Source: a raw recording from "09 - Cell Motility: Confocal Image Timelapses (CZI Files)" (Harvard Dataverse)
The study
Live cells with a constitutive red reporter were imaged hourly in hydrogels (3D culture inferred) under three conditions, Control, Stiff and CondMed (meanings inferred: untreated, gel stiffening, conditioned medium), with three gels per condition and three fields per gel, in four sessions. Species, cell type, gel composition, treatment timing and dose, and the meaning of hour 0 are not stated.

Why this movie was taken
It is one of many routine recordings made for cell tracking, not chosen for an event. It shows Stiff, gel 3, field 2: 10 frames, 1 h apart, labelled hours 15-24. Left (grey): red reporter, maximum projection of 27 planes (nominal step 5.67 µm). Right: the same signal in red over brightfield (middle plane only), which the authors used to track gel drift. Both panels show one 639 µm field; 10x/0.30, 1.07 µm/pixel. Drift in xy and focus is uncorrected, so motion shared by the whole field is gel or stage drift, and cells can brighten or fade by entering or leaving the imaged depth. The projection hides movement in depth; the brightest parts saturate. Objects without red may still carry the reporter; large round outlines are unidentified.

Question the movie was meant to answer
Do individual cells move or change shape relative to the gel over these hours, and how much?

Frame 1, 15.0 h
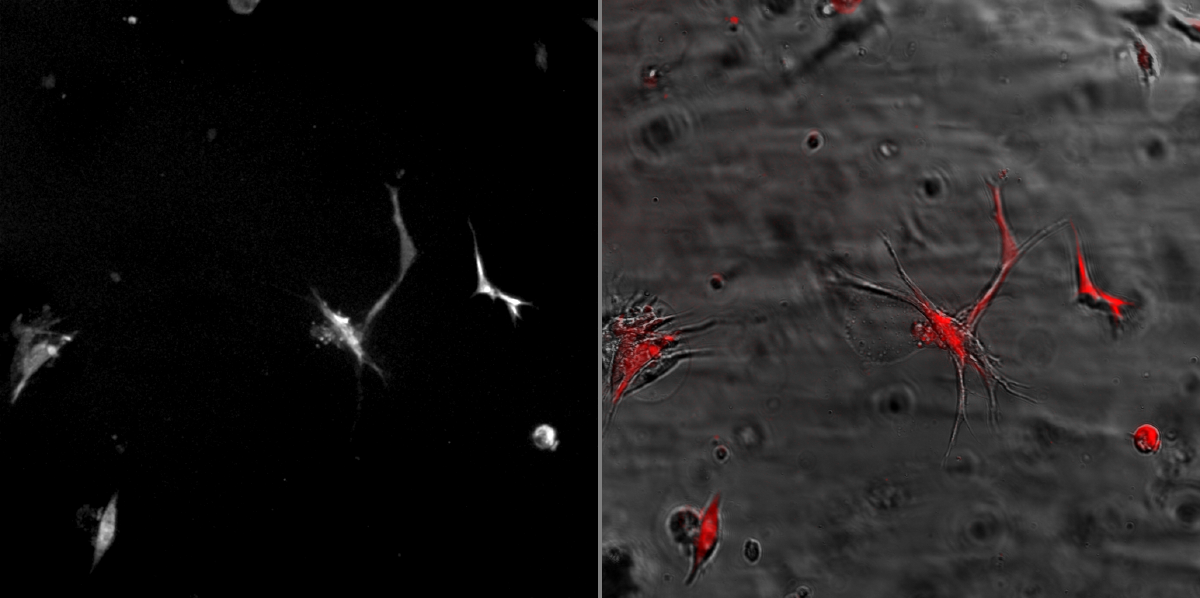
Scattered cells, probably embedded in three dimensions, are probing a hydrogel they must grip, deform or cut through to move. In other mesenchymal cells in 3D, actin pushes out thin processes, adhesions such as integrins anchor them where the gel offers ligands, and myosin pulls the body forward. If the mesh is tighter than the nucleus, the cell also has to degrade or displace it (PMC6158345). Stiffening can strengthen traction but also confine cells, so the recording tests whether these cells advance or only remodel their arms. The reporter marks cell bodies; it does not report adhesion, force or proteolysis.

At 15 h the cells are already polarised to differing degrees. The central cell, lying against an unidentified round body with a dotted surface, sends out several slender processes, some reaching about 100 µm, and brightfield shows them extending beyond the detectable reporter. A dimmer elongated limb meets it; its swollen middle suggests a second cell's body, though it could be a thick branch. From that middle a reporter-poor process runs to the long tip of the neighbouring angular cell, so the two may already touch. The cell at the left edge is broad with many fine projections, and a spindle cell lies beside another round body. One compact, rounded cell has only a short stalk; it could be unspread, dividing or dying. One frame cannot show which cells are moving.

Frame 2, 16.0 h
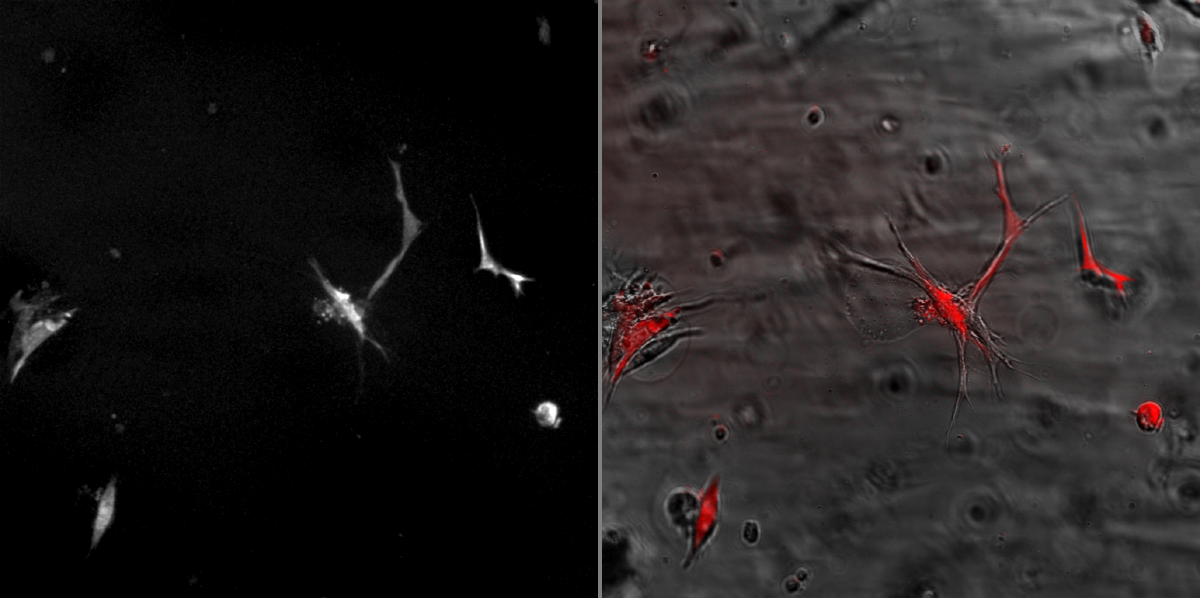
The cells mainly hold their ground this hour and remodel at their edges. Every cell shifts about 20-25 µm in the same direction as the unlabelled bodies around it, so this is gel or stage drift, not migration. Landmarks also spread apart by just under 1%, so the gel is probably swelling or relaxing, and differences of a few micrometres should not be read as crawling.

Against that background, the faint tip of the angular cell's fork shortens by roughly 5 µm while its body and long opposite arm keep pace with the gel. It may have drawn in a weakly anchored tip, but its reporter also dims by about a fifth, so poorer detection of thin cytoplasm could look the same. The dim limb's swelling becomes more pointed where its reporter-poor process leaves toward the angular cell. Three arms meeting there favour a second cell body, though a branch remains possible. The central cell keeps its main arms, consistent with stable anchorage, and a few very short spikes now edge its granular cluster where it faces the dotted round body.

The compact cell stays round with a small attached bleb or fragment; it neither spreads nor visibly divides, leaving its state unresolved.

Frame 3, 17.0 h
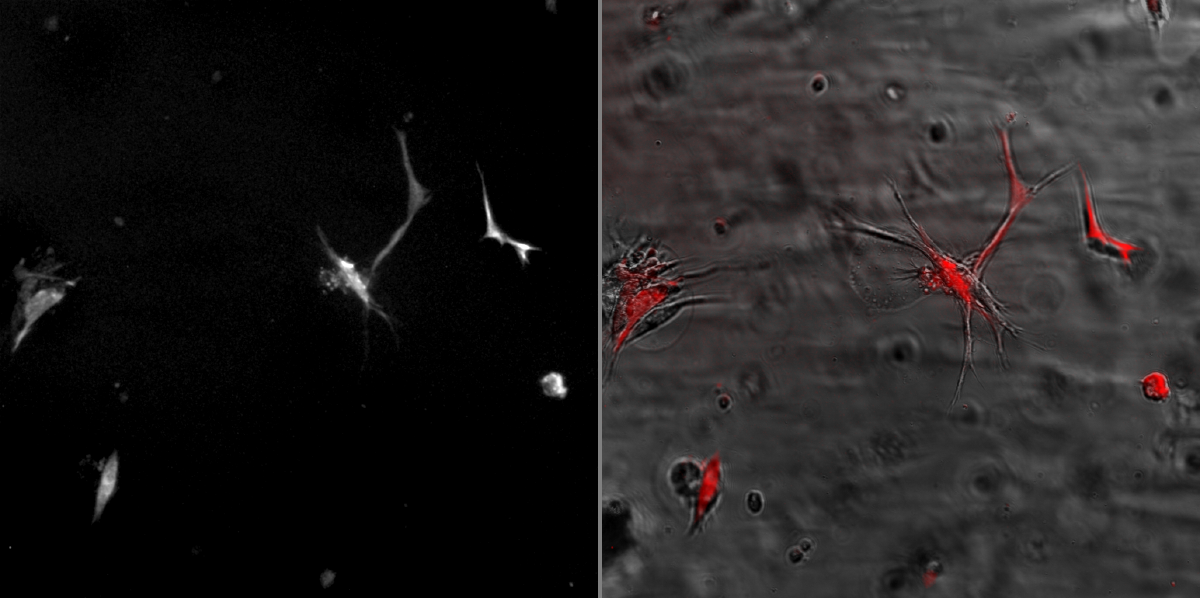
The central cell sends out a new fan of fine processes, the clearest protrusion so far. They leave its granular cluster and run about 35 µm over the dotted round body, where only very short spikes stood an hour ago. The body's surface dots are equally sharp at both times, so a focus change is unlikely to have revealed them. Actin probably drives this growth, and the round body may offer an open or adhesive surface that the surrounding mesh does not.

Cell bodies, long arms and unlabelled landmarks all move about 30-35 µm together, so there is still no clear crawling. The central cell's reporter now reaches farther along a curved lower process, roughly 60 µm instead of 35-40 µm, although brightfield already showed an arm there; cytoplasm may be filling it, or the arm may be better imaged. A thin labelled strand again links the dim limb to the central cell, as at 15 h after fading at 16 h; it fits cell contact or a true branch equally well.

The angular cell's fork keeps its shape, so its remaining tips are probably anchored. The compact cell becomes more lobed where its bleb met the body, suggesting an active, contractile cortex. It retains its reporter, which argues against lysis, but early death remains possible.

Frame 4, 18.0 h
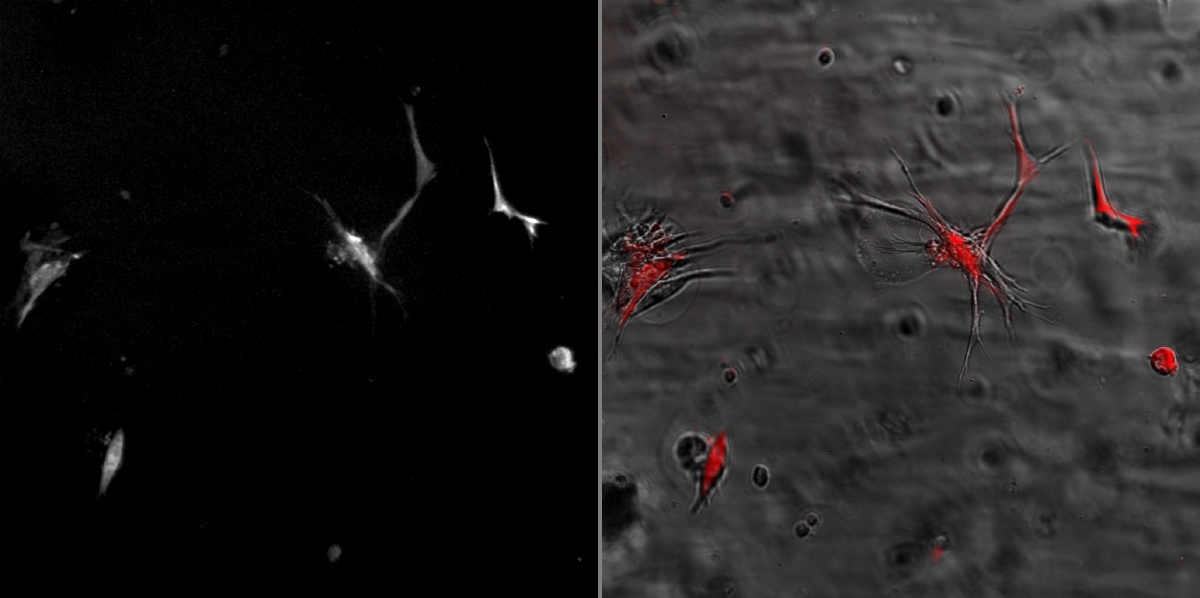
The central cell's fan lengthens over the dotted round body, its longest strand going from about 35 to about 50 µm and splitting into finer branches. Growth of around 15 µm in an hour, fanned out from one cluster, fits exploratory actin-based protrusion. The cell's reporter also reaches about 10 µm farther along its upper process although overall signal is falling, so cytoplasm is probably entering that arm; along the curved lower process it reaches about as far as before.

Bodies, long arms and unlabelled landmarks move together by about 25-30 µm, leaving no clear migration after allowing for drift. The lower tine of the angular cell's fork grows by roughly 5 µm at its faint tip and tapers more finely, while its sister tine, body and opposite arm move with the gel. The fork is therefore still exploring, although a tip tilting in depth could look similar. Extension without the body following suggests that the new tips have not yet generated enough traction, or that the mesh or other arms restrain these cells.

The compact cell's lobe becomes smaller and its outline rounder, consistent with a bleb being drawn back by the cortex.

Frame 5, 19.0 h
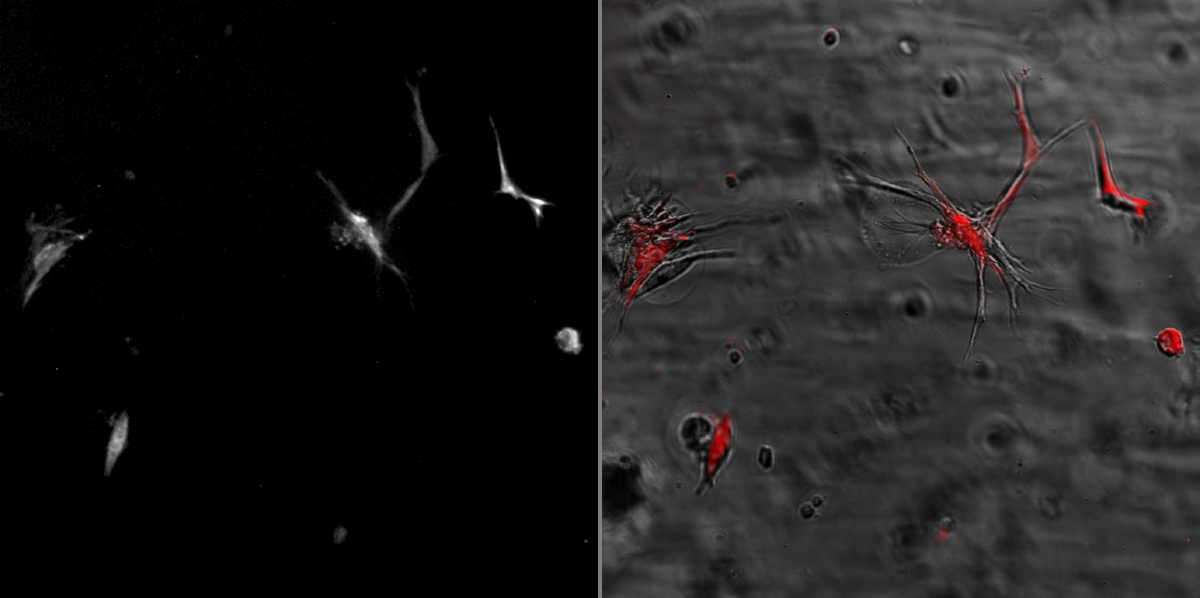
The central cell keeps extending over the dotted round body: its fan approaches 60 µm, and two new strands diverge from it, one toward the cell's long arm and one toward the opposite rim. Branching outward while the body stays put looks like a search for anchorage.

Bodies and unlabelled landmarks move together by about 20 µm, now with little difference from top to bottom, so four successive hours give no convincing crawling. The central cell's reporter is stronger along its upper process and reaches roughly 5-8 µm farther along one curved lower process, while a fainter neighbouring strand becomes harder to see. Brightfield shows these processes persisting and the field's overall signal is dimming, so the gains probably reflect cytoplasm moving into established arms, whereas the fading strand may be a detection loss. Opposing arms may balance their pulls and hold the body in place.

The angular cell's fork keeps its new shape: last hour's longer tine neither advances clearly nor collapses, so it may have found some hold without drawing the body forward. The dim limb's reporter-poor process still ends at or close to this cell's long tip, but contact is unproven without depth information. The compact cell keeps a small irregular lobe and still does not spread.

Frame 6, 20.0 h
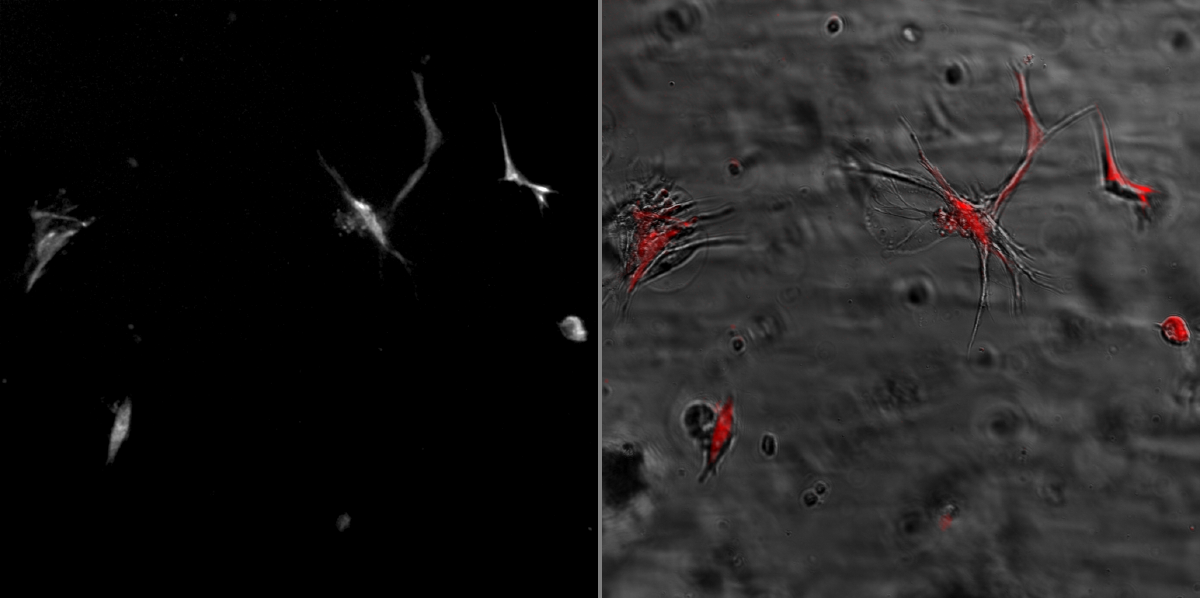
The central cell's fan reaches the edge of the dotted round body: the lower strand now ends at its rim after a run of about 50 µm, and an upper strand meets the line of the cell's own long arm, though their depths may differ. The cell is spreading protrusions across this surface while its body, like the landmarks, simply drifts about 14 µm with the gel.

The central cell's lower processes carry fainter reporter yet persist in brightfield. Control fields imaged over the same hours also reach their dimmest around now, so this is mainly an imaging change and need not mean lost cytoplasm. Against that dimming, reporter reaches farther along its upper process, so cytoplasm has probably continued into that arm.

The compact cell's outline turns from round to more angular and elongated. Its pointed corner lies at the base of the thin stalk seen since 15 h, so it is not a new protrusion; the cortex is probably reshaping around an existing attachment, or the cell has rotated. Retained reporter still argues against lysis.

The angular cell's fork keeps both tines, consistent with anchored tips. The dim limb's process meets this cell's long tip more sharply than before; contact is possible, but overlap in depth remains an alternative.

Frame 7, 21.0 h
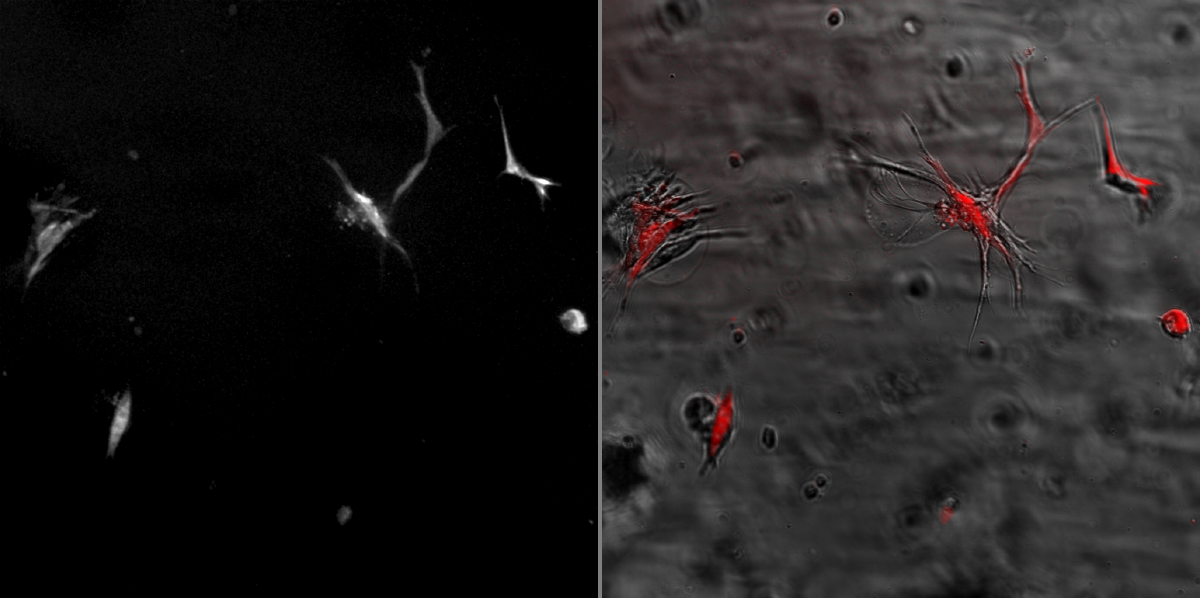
The central cell sweeps its fan along the rim of the dotted round body, where several curved, nearly parallel strands now bend around the edge toward its long arm. They keep to the body's outline, so its surface or boundary is probably guiding them.

Bodies, arms and unlabelled landmarks shift together by only about 8 µm, so the drift is slowing and there is still no clear crawling. The reporter in the central cell's lower processes, dimmed last hour, is again visible along two of them with little matching growth in brightfield; signal recovers across the field, so detection is the simpler cause. In the dim limb, reporter starts to show in the first 15-20 µm of the process toward the angular cell. That arm was already there in brightfield, so cytoplasm may be starting to enter it.

The compact cell becomes rounder and its corner blunter, while its thin stalk and small irregular projections remain. This favours cortical remodelling or rotation over the start of spreading.

At the left-edge cell, a thin lower process is visible farther than last hour but no farther than at 19 h, so it has come back into focus and has not clearly grown. The angular cell's fork is essentially unchanged, consistent with continued anchorage.

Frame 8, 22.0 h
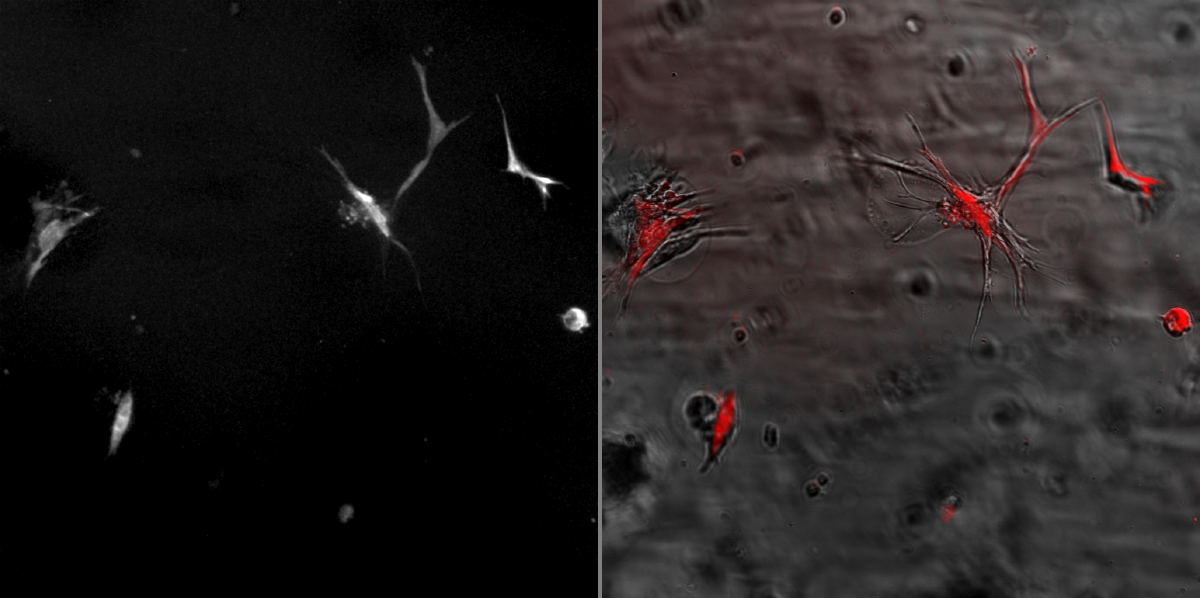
The central cell partly withdraws its fan: the curved strands along the rim of the round body have gone and the longest remaining strand ends about 10-15 µm short of where it was. The surviving upper and lower strands look thicker. Strands that failed to hold were probably retracted while anchored ones were reinforced.

Cytoplasm also appears to fill the dim limb's process toward the angular cell. Reporter now extends about 35 µm along it, where there was almost none before; at 16 h the limb was about as bright and this stretch was empty, so brighter imaging alone cannot explain it. The central cell's reporter reaches some 10 µm farther along its upper process and slightly farther along a lower one, but these smaller gains accompany a brighter field and may be better detection. The granular cluster beside its body persists; its puncta could be vesicles or surface blebs.

Drift is down to about 3 µm, and bodies and unlabelled landmarks move almost identically, leaving no detectable crawling. The left-edge cell's lower process can no longer be followed as far in brightfield, which fits a focus change. The angular cell keeps its fork, and the compact cell remains rounded with a small projection, still not spreading.

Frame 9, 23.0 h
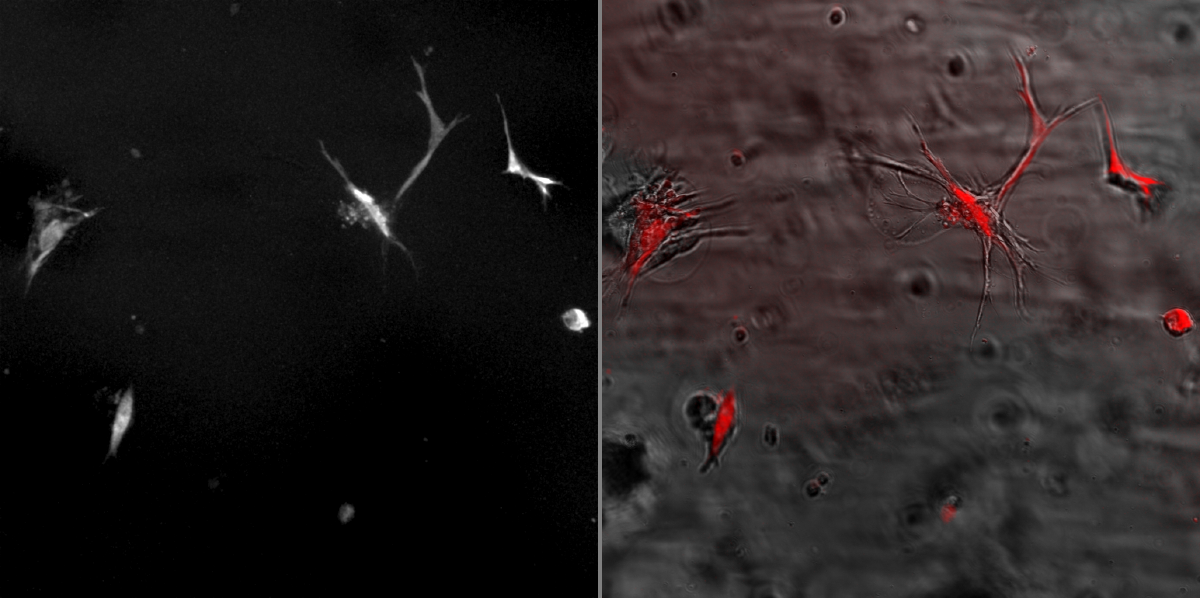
The cells stay anchored, and with almost no drift this hour their immobility is plain: the central body, the angular cell's long tip and the unlabelled landmarks hold position to within a few micrometres. Any pulling by the arms is probably balanced, or too weak to move the body through the gel. The central cell's remaining fan strands also persist on the round body.

The central cell's reporter now reaches roughly 15-25 µm less far along its curved lower process, although the arm persists in brightfield and the field is brighter overall. Cytoplasm may have drawn back from the arm's end; a tilt in depth or a faint tip lost in the raised background would look similar. The upper process shows no matching loss.

The dim limb's process toward the angular cell keeps its reporter, so last hour's filling has lasted, and small side spikes on it now carry signal as a split end. A short spur on the limb's upper arm is bright; it was faint at 20-21 h and indistinct at 22 h, so it has returned or is better resolved. The angular cell keeps its fork, and the compact cell becomes slightly more angular without spreading, continuing its reversible shape changes.

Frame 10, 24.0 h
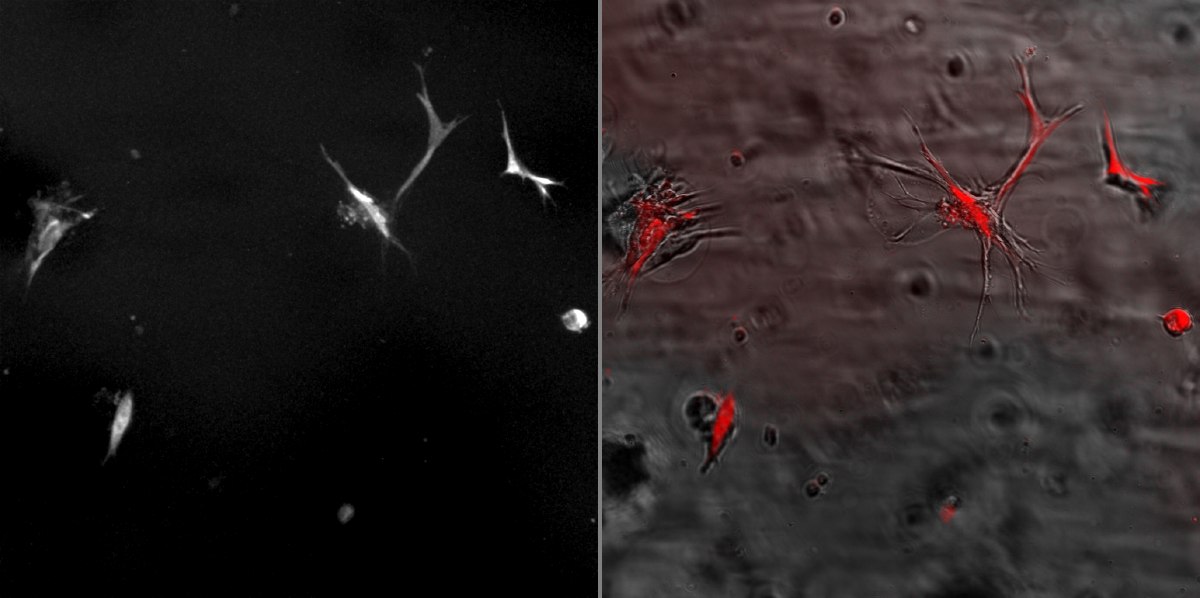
The dim limb and the angular cell come apart, the clearest single-hour change in the movie. The limb's process, whose end met the angular cell's long tip in brightfield at 23 h, has drawn back by about 18 µm and now ends bluntly. The long arm's reporter tip has retreated by roughly 6 µm, leaving a gap of about 18 µm, and a small nub has appeared along that arm. Both ends retreat while the surrounding gel stays equally sharp, which favours real shortening over a focus change. A shared contact, or adhesions near it, probably gave way and the arms shortened by elastic recoil or myosin contraction; the movie reports neither. The angular cell's body did not spring toward its fork, so that arm was probably not its main restraint.

The limb also redistributes its reporter: its upper arm beyond the spur loses about half its signal, while the spur and the process toward the angular cell stay bright. That upper arm is probably emptying or thinning. One fork tine of the angular cell has turned at its tip and another carries a fine new extension, so this end still explores. The compact cell stays rounded.

Across ten hours, these cells remodel protrusions with no clear migration; this field alone cannot assign that to stiffening.

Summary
These cells hold themselves in the gel with long arms and remodel their protrusions without moving their bodies. In other mesenchymal cells in 3D, actin extends arms, adhesions grip the matrix and myosin pulls; this reporter shows none of these directly. From 15 to 21 h, cells and unlabelled landmarks shift together by about 130 µm and the field expands by about 2%, probably as the gel swells or relaxes. Both nearly stop by 22-24 h.

The central cell keeps its main arms but grows a fan of fine processes over a dotted round body: the fan appears at 16-17 h, reaches the rim by 20 h, sweeps along it at 21 h, then partly withdraws and thickens. The dim limb's process meets, or overlaps, the angular cell's long tip from the start. Cytoplasm enters that process at 21-22 h, and by 24 h it has drawn back about 18 µm and the angular tip about 6 µm. The angular cell's fork changes by only about 5 µm. The compact cell repeatedly changes outline, keeps a thin stalk and does not spread. Opposing traction or confinement probably holds the bodies, but neither was measured.

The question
Largely yes for shape, and no for movement. Over nine hours, the measurable bodies move no more than about 2-5 µm relative to surrounding landmarks, close to the error left by uneven gel strain; the 22-24 h frames are the cleanest test. Protrusions change far more: the fan grows to about 60 µm and the limb's process shortens by about 18 µm. Changes in reporter reach are less secure, because signal dims to 20 h and recovers by 24 h in control fields too; the filling of the limb's process is the clearest exception. Movement in depth is unresolved. Cells in two control fields moved only about 1-3 µm by the same measure, so this field's immobility cannot be credited to stiffening; the samples are too small to exclude an effect.

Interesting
1. The dim limb and angular cell separate by 24 h. Both ends retreat, which suggests a released contact or adhesion under tension, with moderate confidence; true contact beforehand is uncertain. Membrane and adhesion labels with finer z-stacks would test contact, and laser cutting would test tension.

2. The central cell's fan grows within a few hours, then loses some strands and thickens others. Growth is fairly certain because the round body's surface dots stay equally sharp. The cell may be exploring an easier path or a more adhesive surface. Identifying the round body, with actin and gel labelling, would distinguish these.

3. The compact cell becomes lobed at 17 h, angular at 20 h and rounder by 22-24 h, at nearly constant projected area. Reversible cortical activity is fairly likely, but its cause is unclear: failed spreading, early death or prolonged mitosis. Faster imaging with viability, caspase and DNA markers would separate them; myosin inhibition would test contractility.

